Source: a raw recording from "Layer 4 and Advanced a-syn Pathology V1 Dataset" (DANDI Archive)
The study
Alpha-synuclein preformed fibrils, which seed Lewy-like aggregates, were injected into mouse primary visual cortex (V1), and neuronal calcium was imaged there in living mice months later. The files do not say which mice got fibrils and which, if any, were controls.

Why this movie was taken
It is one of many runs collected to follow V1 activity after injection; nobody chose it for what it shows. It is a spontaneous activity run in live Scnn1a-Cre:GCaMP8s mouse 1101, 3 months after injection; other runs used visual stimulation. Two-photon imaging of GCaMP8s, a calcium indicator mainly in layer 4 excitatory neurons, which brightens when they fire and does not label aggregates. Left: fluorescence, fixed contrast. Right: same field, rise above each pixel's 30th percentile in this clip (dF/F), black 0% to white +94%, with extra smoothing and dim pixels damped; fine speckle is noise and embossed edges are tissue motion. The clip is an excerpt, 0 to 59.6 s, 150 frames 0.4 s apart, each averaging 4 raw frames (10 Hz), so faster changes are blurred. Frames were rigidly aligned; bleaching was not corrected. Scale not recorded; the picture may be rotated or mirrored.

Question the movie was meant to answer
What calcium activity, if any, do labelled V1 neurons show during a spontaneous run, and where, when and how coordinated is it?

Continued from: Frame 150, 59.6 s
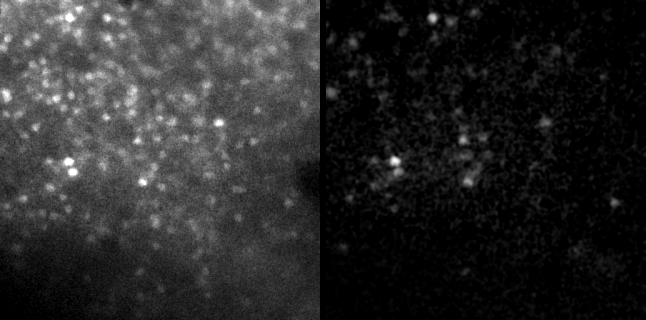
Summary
Layer 4 excitatory neurons receive thalamic input, excite one another and are restrained by inhibitory cells. Firing lets in calcium, which brightens GCaMP8s until it is cleared. Here small groups fired in staggered waves separated by lulls, most densely in the first 20 s. A scattered burst rose at 0.8 s and ended by about 2.8 s. Larger waves followed from 3.6, 5.2 and 8.0 s, recruiting largely different cells, with clusters near the dim-region border and scattered somata elsewhere (6.0 s). From 11 to 17 s, activity passed to a neighbouring trio and then a distant group. The network fell nearly silent by 23.6–24.8 s, was recruited sparsely from 25.6 s, and had a local burst at 35.6–36.4 s. One neuron stood almost alone at 44.0 s. Another wave built from 51.2 to 52.8 s, and small groups were active again at 56.8–59.6 s. The neuropil signal also swung by roughly 15–20% either way across the whole field. Fluctuating shared input, perhaps with recurrent excitation, probably drove this, while some cells kept firing through the lulls.

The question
The movie answers this partly. Labelled neurons clearly show spontaneous calcium transients: discrete somata brighten in both views at 6.0, 8.8, 44.0, 52.8 and 59.6 s. Activity is sparse, spread across the labelled area with some local clusters, and arrives in irregular waves lasting about one to several seconds. About fifteen cells are raised at a time in the first 20 s, against three or four later. Coordination is loose but real: up to 33 of 135 cells that ever fired are raised together (5.2 s), against at most about 20 when each cell's activity is shifted randomly in time. Still, neighbours often rise or fade in different frames, and most somata stay quiet. The diffuse signal rises and falls together across labelled and dim tissue, while quiet somata keep their contrast and sharpness, so it is probably field-wide neuropil activity rather than light or focus. It rises and falls partly with the number of active somata. Brain movement accompanies the first 6 s and, slightly, 50.8 s, so the rises at 3.2 and 50.8 s are less certain. Firing order below 0.4 s is unresolved, and any alpha-synuclein effect cannot be judged without treatment identity or controls.

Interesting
1. Some neurons stay bright for seconds while neighbours are quiet, notably a member of the distant group from about 11.6 to 27 s and the cell beyond the dark patch from 42.8 to 47.2 s. Prolonged spiking is likely; impaired calcium clearance is possible. I am confident of the long signal, not its cause. Simultaneous cell-attached recording would separate these, and later phospho-synuclein staining could show whether such cells carry aggregates.

2. The touching pair is active repeatedly, but its members swap dominance between bouts: one leads at 6.0, 56.4 and 59.6 s, the other at 18.4, 28.8 and 52.8 s. They may share input yet integrate it differently. I am fairly sure of the swap, less so of its cause, since signal could leak between touching cells. Neuropil-corrected, unaveraged traces and single-cell optogenetic stimulation would test sharing and connection.

3. Successive early waves recruit largely different cells (3.6–8.8 s), and the network then quiets for half a minute. Shifting thalamic or cortical drive, adaptation of cells that have just fired, or falling arousal after the early movement could explain this. It is tentative, from one minute of recording. Longer runs compared with shuffled data, plus pupil and locomotion tracking, would show whether the groups recur and follow arousal.

